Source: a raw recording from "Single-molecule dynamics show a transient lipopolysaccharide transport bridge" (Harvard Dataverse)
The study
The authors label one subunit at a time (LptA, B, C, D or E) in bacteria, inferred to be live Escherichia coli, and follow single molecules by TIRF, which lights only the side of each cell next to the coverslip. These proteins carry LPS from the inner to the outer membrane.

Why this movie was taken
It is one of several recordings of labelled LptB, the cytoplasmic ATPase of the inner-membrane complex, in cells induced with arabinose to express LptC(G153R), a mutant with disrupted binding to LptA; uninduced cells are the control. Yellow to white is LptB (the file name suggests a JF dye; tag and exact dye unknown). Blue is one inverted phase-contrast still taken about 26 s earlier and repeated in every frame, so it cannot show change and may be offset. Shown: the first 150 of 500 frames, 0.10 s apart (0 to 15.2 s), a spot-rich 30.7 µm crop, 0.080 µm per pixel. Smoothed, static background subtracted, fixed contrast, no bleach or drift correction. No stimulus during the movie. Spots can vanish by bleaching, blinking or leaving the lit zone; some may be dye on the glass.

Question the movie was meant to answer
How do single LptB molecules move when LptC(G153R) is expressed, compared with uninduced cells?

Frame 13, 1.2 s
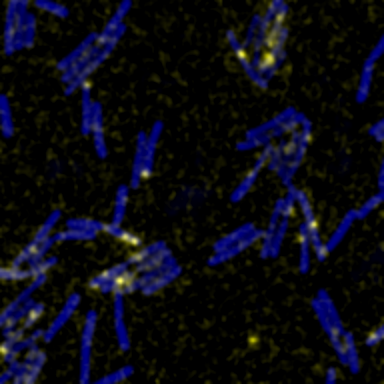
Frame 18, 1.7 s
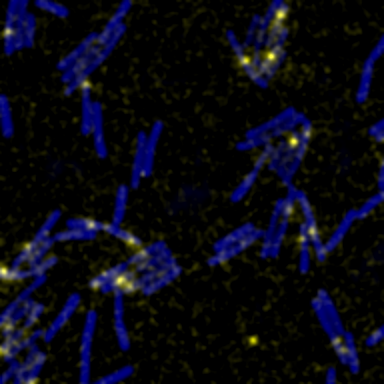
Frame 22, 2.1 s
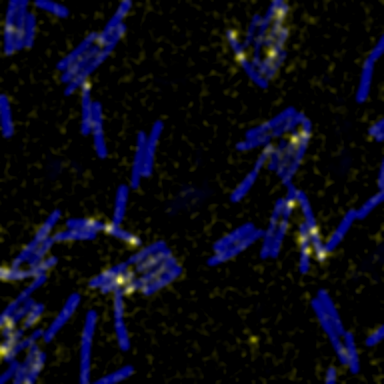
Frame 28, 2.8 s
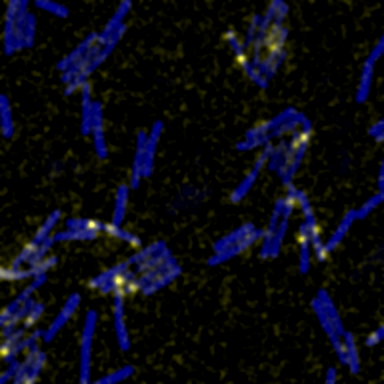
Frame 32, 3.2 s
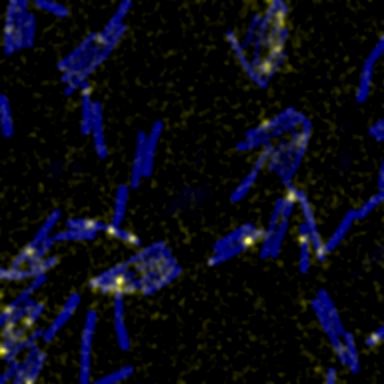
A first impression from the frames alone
LptB occupies two sites about 0.8 µm apart, moves from one to the other, and later signal returns to the first. Frames: an LptB spot stays on the double rod from about 0.4 to 3.8 s (intermittently sampled). It appears progressively nearer the junction at 3.9, 4.3 and 4.7 s. Signal is then seen repeatedly at the junction-side site to about 13.1 s, and by 14.7-15.2 s a spot is back near the original position. The notes describe pieces of this, but not the outward move, the long stay and the return to the same place. Distances are estimated by eye from the contact sheets. Established: free inner-membrane diffusion should not favour particular positions. Inference: there may be two lasting docking places, such as outer-membrane Lpt sites or confinement zones, between which an unbridged complex exchanges. Several blinking molecules could mimic this.

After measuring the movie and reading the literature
One LptB spot shifts between two cell positions
In one bacterium a glowing LptB spot stayed about 4 s at one place, slid 0.8 µm to the end of the cell, signal stayed there about 9 s and then moved back, but such there-and-back paths are no commoner than plain random wandering predicts, so fixed docking sites are not shown.

Tests the docking claim needs: a translocon label (not available), the remaining 350 frames (not available), one identified molecule throughout (not met), and a there-and-back rate above plain diffusion (run; came out against).

LptB is the ATPase of the inner-membrane complex that feeds lipopolysaccharide into the transport bridge. If a bridge ties the complex to an outer-membrane partner it should slow or stop; if the bridge breaks it should wander. The reader saw a spot stay, move 0.8 µm, stay and come back.

The pixels bear this out in the one chain named. The spot was at the first place in 36 of 38 frames (5-42), passed through intermediate positions in 42-47, and signal lay 0.79 µm away in 72 of 88 frames (47-134) before moving back to within about 0.12 µm of its start. Drift was below 0.03 µm, and a separate automatic linker recovered the same path. The second place is not at the side rod but about a quarter of a micrometre from the gap between two rods in line: a pole or septum.

The meaning is open. Both stays are loose: spread 0.11-0.13 µm against 0.07 µm for a held spot in a cell and 0.03 µm on glass. Within each, D is about 0.025 µm²/s and the MSD levels off. With noise matched to the data, uniform diffusion gives two tight sites in 0.7-3.5% of simulations and two sites, return and a fast hop together in at most 0.11%. Those values hint at a change of mobility, but the chain was picked by eye and they are unadjusted.

The wider count speaks against a special behaviour. There-and-back paths occurred in 6 of 152 induced tracks (this one included) and 0 of 24 uninduced tracks, against 11 of 320 simulated diffusing tracks. A return this close is expected by chance in 6-25% of two-site paths. The long second stay has gaps and other spots nearby, with more than one signal in frames 77 and 85-88, so a single molecule is not shown. Projection at a curved pole and the spot-rich crop may make the second place look special.

The source paper could not be read; the record ties the movie to its Figure 2c. The nearest paper opened is PMC5852019, where a bridge gives inner-membrane TolA the restricted mobility of outer-membrane proteins; PMC5147803 reports TonB confined to a 0.27 µm radius. What remains is one real LptB trajectory, probably slow, unevenly confined diffusion ending at a pole. Revisited docking sites stay possible at under 10%.

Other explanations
1. Two fixed docking sites (translocons or zones) exchanging one complex: about 10%. For: MSD plateaus; return within 0.12 µm. Against: 6/152 is no more than simulated diffusion; stays of 0.11-0.13 µm spread against 0.07 µm for a held cell spot and 0.03 µm on glass; a return within 0.2 µm happens by chance in 6-25% of simulated two-site paths; the return stay is 9 frames; no LptD label. 2. Two or more blinking molecules for part of the record: about 25%. For: gaps, simultaneous spots at 77, 85-88, 95, B dimmer than A (124±40 versus 167±47). Against for the moves: intermediate positions in sequence, and A and B not lit together above threshold except the amplitude-44 fit at frame 42. 3. Pole geometry (crowding of positions at a curved end seen in projection, dimmer in TIRF): adds to B, cannot make A. 4. Drift or splicing: <1%. Rivals 1-3 can overlap.

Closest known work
Nearest opened: PMC5852019 (passages). Inner-membrane TolA, normally free, takes on the restricted mobility and clustering of outer-membrane proteins when a transient colicin bridge couples the membranes. Same: single-molecule TIRF in E. coli, bridge-linked restriction of an inner-membrane protein. Differs: not Lpt; no there-and-back move in the passages read. PMC5147803 (passages): TonB confined to 0.266 µm radius, FepA 0.18 µm; similar scale, other proteins, no site exchange in the passages read. PMC12594526 (passages): slow membrane diffusion of RNase E, D about 0.014 µm²/s. PMC11458178, PMC12498426, PMC12738788 (opened with search words): Lpt structure or spectroscopy, no trajectories found. What is left as new: one LptB example in an LptC(G153R) cell, not a new kind of behaviour. The source paper is likely closer but was not readable.

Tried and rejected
Came out against the docking reading: there-and-back rate 6/152 against 11/320 for simulated diffusion; one-way shifts 9-43% in simulated tracks at D 0.02-0.03 depending on track length against 29/164 measured; spread at A and B larger than a held spot. Induction-specific effect: not shown (p=0.14 one-way; 6/152 versus 0/24 returns; induced movie ind0921-003 gave 0/44). Replaced: the first return search missed the known case and its zeros are dropped; the first simulations used too little noise and are replaced by a check. The matched noise (0.05-0.07 µm) exceeds that of the held cell spot (about 0.044 µm from its one-step MSD), so a check leans toward the null. Raw-data handling: smoothing widens spots, a 2D projection piles up positions at the pole, and the spot-rich crop and hand choice favour striking paths; static background subtraction cannot move a spot. None of these makes the two moves, but projection and selection can make B and the pattern look special. Not possible here: two-colour LptD, unsmoothed data, frames 151-500.

